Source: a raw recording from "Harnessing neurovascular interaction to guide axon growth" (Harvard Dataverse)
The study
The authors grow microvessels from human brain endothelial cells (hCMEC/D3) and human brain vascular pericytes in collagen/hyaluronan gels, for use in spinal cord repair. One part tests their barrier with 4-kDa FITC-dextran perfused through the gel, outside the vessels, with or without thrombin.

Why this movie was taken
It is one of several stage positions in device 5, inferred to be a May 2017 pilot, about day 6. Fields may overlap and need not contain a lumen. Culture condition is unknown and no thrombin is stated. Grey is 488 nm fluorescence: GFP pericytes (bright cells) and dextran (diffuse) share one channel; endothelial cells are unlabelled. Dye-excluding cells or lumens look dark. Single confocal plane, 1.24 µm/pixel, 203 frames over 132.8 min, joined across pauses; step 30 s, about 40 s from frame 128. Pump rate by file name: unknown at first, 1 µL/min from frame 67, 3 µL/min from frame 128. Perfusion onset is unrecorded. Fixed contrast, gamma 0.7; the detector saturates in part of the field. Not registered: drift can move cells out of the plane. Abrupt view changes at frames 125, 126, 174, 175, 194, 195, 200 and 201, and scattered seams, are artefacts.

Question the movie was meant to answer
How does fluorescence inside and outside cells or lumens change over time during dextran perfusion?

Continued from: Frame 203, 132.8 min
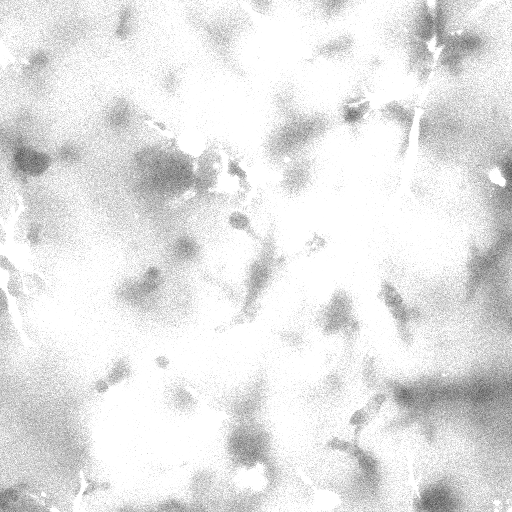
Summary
In this engineered brain-microvessel gel, 4-kDa dextran supplied outside the vessels spreads through the hydrated matrix, while intact membranes should exclude it. Times here include the recording pauses, so mid-movie ones run up to about 13 minutes earlier than the frame labels. At first nearly all the light was pericyte GFP and the matrix was near black. Dextran appeared at about 15 minutes on the stellate-pair side of the branching tract and three to four minutes later beyond it. It then filled the gel at a nearly constant pace through the 1 µL/min (from 40 min) and 3 µL/min (from 79 min) recordings. The brightness jumps between these recordings are accounted for by unrecorded minutes, and the higher flow setting did not visibly speed delivery. From about 117 minutes loading became roughly ten times faster, in this field and in three neighbours at once, then levelled off by about 130 minutes. GFP-dominated cells brightened much less than gel, so a change in detection is unlikely; a device-wide rise in dye supply or flow is probable, but its cause is unrecorded. Dark spindles, round bodies and bands, probably unlabelled endothelial cells or vessel segments, gained definition without filling. Pericyte bodies stayed anchored, while many fine processes beaded, faded or were masked by dextran. The dimmer frames (125, 174, most of 194 and 200, and parts of 193 and 198) show another plane, probably deeper at the same position, whose gel also loaded over time.

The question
The movie answers this partly. Outside cells, fluorescence clearly rises: the matrix is near black at 0 min, dim at 53 min (frame 93), bright at 110 min (frame 173) and largely saturated at 132.8 min. Saturation hides the late rate in the brightest gel, but unsaturated gel shows a plateau over the last three frames, as do neighbouring fields. Within dye-excluding structures, fluorescence also rises, in near-constant proportion to the gel around them: the spindle stays near 0.7 of its surroundings from 53 to 125 min. That fits blurred dye above and below better than progressive entry, though partial entry that keeps pace with the gel is not excluded. Pericyte interiors cannot be judged because GFP shares the channel. No lumen with a clear wall is resolved, so vessel permeability is not answered.

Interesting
1. Pericyte processes become beaded while cell bodies stay put (frames 93 to 173, 53 to 110 min). In this field some processes also sharpen, as focal drift would cause, but in two neighbouring fields sharp process signal is lost about four to fourteen times more often than gained. Drift alone explains that poorly; local retraction, light stress or GFP bleaching could contribute. Confidence in a real change is moderate, in its cause low. Test with z-stacks, a separate membrane dye, and dye-free or low-light controls.

2. Late in the movie, the oval body, the spindle and a speckled body, and separately the chain from broad band through short rod to curved limb, appear joined by thin threads. They could be endothelial cells linking up or sprouting, revealed by dye and focus rather than newly formed. Confidence is low to moderate; overlap in blur is possible. Test with endothelial labelling, junction staining and three-dimensional imaging.

3. The gel beyond the tract lags early, at about 25 to 35 per cent below the leading side at 35 min, but in the late surge it rises fastest and by 130 min has caught up, except at the outer edge. A lag that disappears suggests distance from the supply rather than a lasting barrier at the tract. The sequence is well supported; its cause is not. Test by reversing perfusion direction, mapping matrix density and measuring recovery after photobleaching.

